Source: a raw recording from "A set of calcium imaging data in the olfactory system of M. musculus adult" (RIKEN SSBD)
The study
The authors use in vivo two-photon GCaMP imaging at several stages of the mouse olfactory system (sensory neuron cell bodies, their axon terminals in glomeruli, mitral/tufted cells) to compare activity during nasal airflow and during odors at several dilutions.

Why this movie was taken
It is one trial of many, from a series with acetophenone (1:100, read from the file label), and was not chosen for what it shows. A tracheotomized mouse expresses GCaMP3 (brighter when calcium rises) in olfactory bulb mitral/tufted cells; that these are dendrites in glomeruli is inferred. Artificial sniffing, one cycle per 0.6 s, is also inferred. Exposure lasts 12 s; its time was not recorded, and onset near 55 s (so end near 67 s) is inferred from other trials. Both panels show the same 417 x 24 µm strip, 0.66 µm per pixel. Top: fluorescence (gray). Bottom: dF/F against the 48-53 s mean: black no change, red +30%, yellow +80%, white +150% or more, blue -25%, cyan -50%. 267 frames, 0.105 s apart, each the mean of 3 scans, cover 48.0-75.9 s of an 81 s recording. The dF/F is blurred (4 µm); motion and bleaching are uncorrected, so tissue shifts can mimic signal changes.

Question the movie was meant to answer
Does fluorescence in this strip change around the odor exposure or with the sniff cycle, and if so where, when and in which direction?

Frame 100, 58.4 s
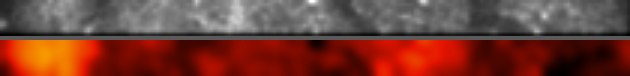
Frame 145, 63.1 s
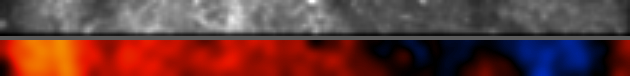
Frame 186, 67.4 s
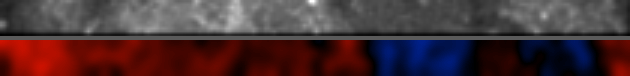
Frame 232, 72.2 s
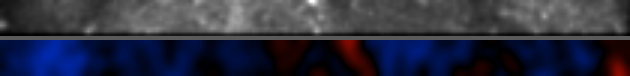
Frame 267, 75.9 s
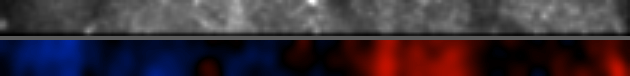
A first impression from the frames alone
Late rebound after odor with almost no sniff rhythm. This patch responds to odor, fades to baseline by about 63 s, sits 5-8% low, then climbs through baseline near 74 s to about +15% at 75.9 s, some 6-8 s after the odor responses end. Its odor response was strongly paced by the 0.6 s cycle, but this rise is almost unpaced while the central dendrites still pulse. Direct drive by airflow or residual odor would be expected to pulse, so the source may be intrinsic: slow release from inhibition, rebound depolarization of the glomerular network, or tonic transmitter release. The notes report the same timing in three repeats, which points to a time-locked event in the animal or the apparatus. The former low patch also brightens briefly at 75.1 s as its bright spot sharpens, so focus contributes to some of the late brightening.

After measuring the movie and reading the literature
Odor-responsive patch rekindles, out of step, after odor
In one mouse, in 4 of 4 repeats, a patch of olfactory bulb dendrites that answers an odor and then dims climbs back above its starting level about 6-7 seconds after the odor ends, and its last 2 recorded seconds follow the sniff rhythm at a very different point of the cycle than during the odor; the cause is untested.

The tests that would settle the cause could not be run: no blank trials, no change of odor duration, no sensory-terminal imaging, nothing after 75.9 s. What follows is one patch in one field, apparently one mouse, in 4 of 4 acetophenone trials.

Patch C, presumably one mitral/tufted glomerulus, responds strongly to the odor in step with artificial sniffing, fades, and sinks about 12% below baseline while neighbors A and B still respond. It climbs from about 68-70 s, crosses baseline at 73.6-74.8 s, 6-7 s after A collapses, and ends at +10 to +22%. A and B do not follow. Correcting slow motion leaves the rise unchanged. The first reader's late rise is real.

'Almost no sniff rhythm' is not. In the last 2.2 s C oscillates at the sniff frequency in 4 of 4 trials (2.4-5.5% against 0.5-1.1% at control frequencies; shuffle p 0.006 or less). Movie 16, the one that was read, is among the two shallowest relative to its rise. The preceding ramp carries no detectable late-phase rhythm, but that test is weak. The argument from absent pulses to an intrinsic source therefore holds at most for the ramp.

The late rhythm sits elsewhere in the sniff. Relative to the center, C peaks at -103 to -111 degrees during odor and at +116 to +125 late: 0.38 s later or 0.22 s earlier in a 0.6 s cycle. The shift survives windows, detrending and sub-strips.

Several results limit this. Patch D shifts in the same direction, clearly in two trials, so the shift may not be special to C. A small sideways motion rhythm is roughly opposite to the late rhythm in 3 of 4; its amplitude ordering and the agreement of all sub-strips argue against it as cause. I withdraw my claim that different dendrites are active: the odor map changes as much within the odor period, and the late map resembles what the trough dimmed.

My explanation, at about 40%, is release from long depression with overshoot, then entrainment by the bulb's sniff rhythm. Residual acetophenone sensed by recovering receptors is nearly as likely (37%); an apparatus event remains open (14%). The nearest paper opened, PMC3578271, already reports OFF responses and post-inhibitory rebound in glomerular-layer cells. What is left as new is the delay and the displaced sniff phase in a patch that had responded to odor. The source paper and the 'odor afterimage' paper could not be read, so novelty is provisional.

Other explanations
1. Residual acetophenone sensed again as adapted receptors recover (about 37%). FOR: weak, sniff-paced and possibly later in the cycle, as expected for a low effective concentration; the shared phase shift in D fits. AGAINST: C's phase stays early (-82 to -125 degrees) as its odor response decays; A and B show no residual excitation; the ramp has no detectable late-phase rhythm. The adaptation-induced latency changes read in PMC4672005 are milliseconds, not 0.2-0.4 s.
2. Apparatus event at fixed clock time, such as a valve or flow change (about 14%). FOR: similar time in all trials, no blanks. AGAINST: slow ramp, 1.2 s jitter, B's rhythm little changed.
3. Spontaneous slow bursting reset by odor (about 5%). FOR: D flickers irregularly. AGAINST: C flat within about 9% before odor in 4 of 4, though only 7 s are visible.
4. Motion, focus, bleaching or processing (about 4%). FOR: rhythmic motion is roughly antiphase to the late rhythm. AGAINST: its amplitude is ordered opposite to C's (largest in 19, where C is weakest; smallest in 20, where C is strongest); a shift would give opposite signs at opposite patch edges, but all five sub-strips agree; correcting slow motion leaves the rise and phase unchanged.

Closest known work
NEAREST, opened: PMC3578271. Juxtaglomerular cells and 2% of 91 responding glomerular regions show OFF responses; in 4 of 7 odor-inhibited neurons firing rebounded above the pre-stimulus level after odor. SAME: suppression and excitation after odor. DIFFERS: other cell class; fast resumption at termination; not preceded by a strong ON response; no sniff-phase change in the passages read. LEFT AS NEW: an ON-responding mitral/tufted patch crossing baseline only 6-7 s after offset, with a sniff phase displaced by about 130 or 230 degrees.
Others opened, passages only:
- PMC4672005: timing changes with concentration and adaptation, during odor, milliseconds.
- PMC8059884: adapting and suppressed glutamate input to mitral/tufted cells; bears on the trough.
- PMC4585128: habituation for minutes after 30 s odor, attributed to peripheral input.
- PMC6397952: responses to concentration decrements on a single-sniff scale.
- PMC6597857, PMC12236928, PMC5719977: inhalation timing, inhibition, odor history; no matching event read.
Not opened: PMC4254087 (abstract, a check: slow mitral bursts, asynchronous among neighbors); PMC3761593 (unavailable, a check: 'odor afterimage', possibly closer than any above).

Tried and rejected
- Different dendrites active late: withdrawn, because the odor map itself reorganizes during the odor (0.37 between 56-58 and 59-61 s).
- Late rise versus undershoot: within-trial values (-0.49 to -0.79) shared frames; recomputed across trials -0.55.
- Spill-over from the center: 4-8% of B's amplitude at -11 to -51 degrees, cannot give 2.4-5.8% at +116 to +125.
- Detrending or window choice: phase stable +111 to +132.
- Fixed-phase mixture of sub-regions: all five shift together.
- Duplicates, saturation in C: none.
- PROCESSING: the fixed contrast, 3-scan averaging (0.105 s, about 5.7 samples per cycle) and light spatial smoothing could damp amplitude but should not move C's phase between epochs relative to B in the same frames (inference). dF/F scaling was not used. Gamma inversion and an unknown detector offset change the size of the rise (movie 16: +19 to +34%), not its sign. Excerpting hides what follows 75.9 s and limits the late window to 2.2 s.
- Movie 18 could not be opened.

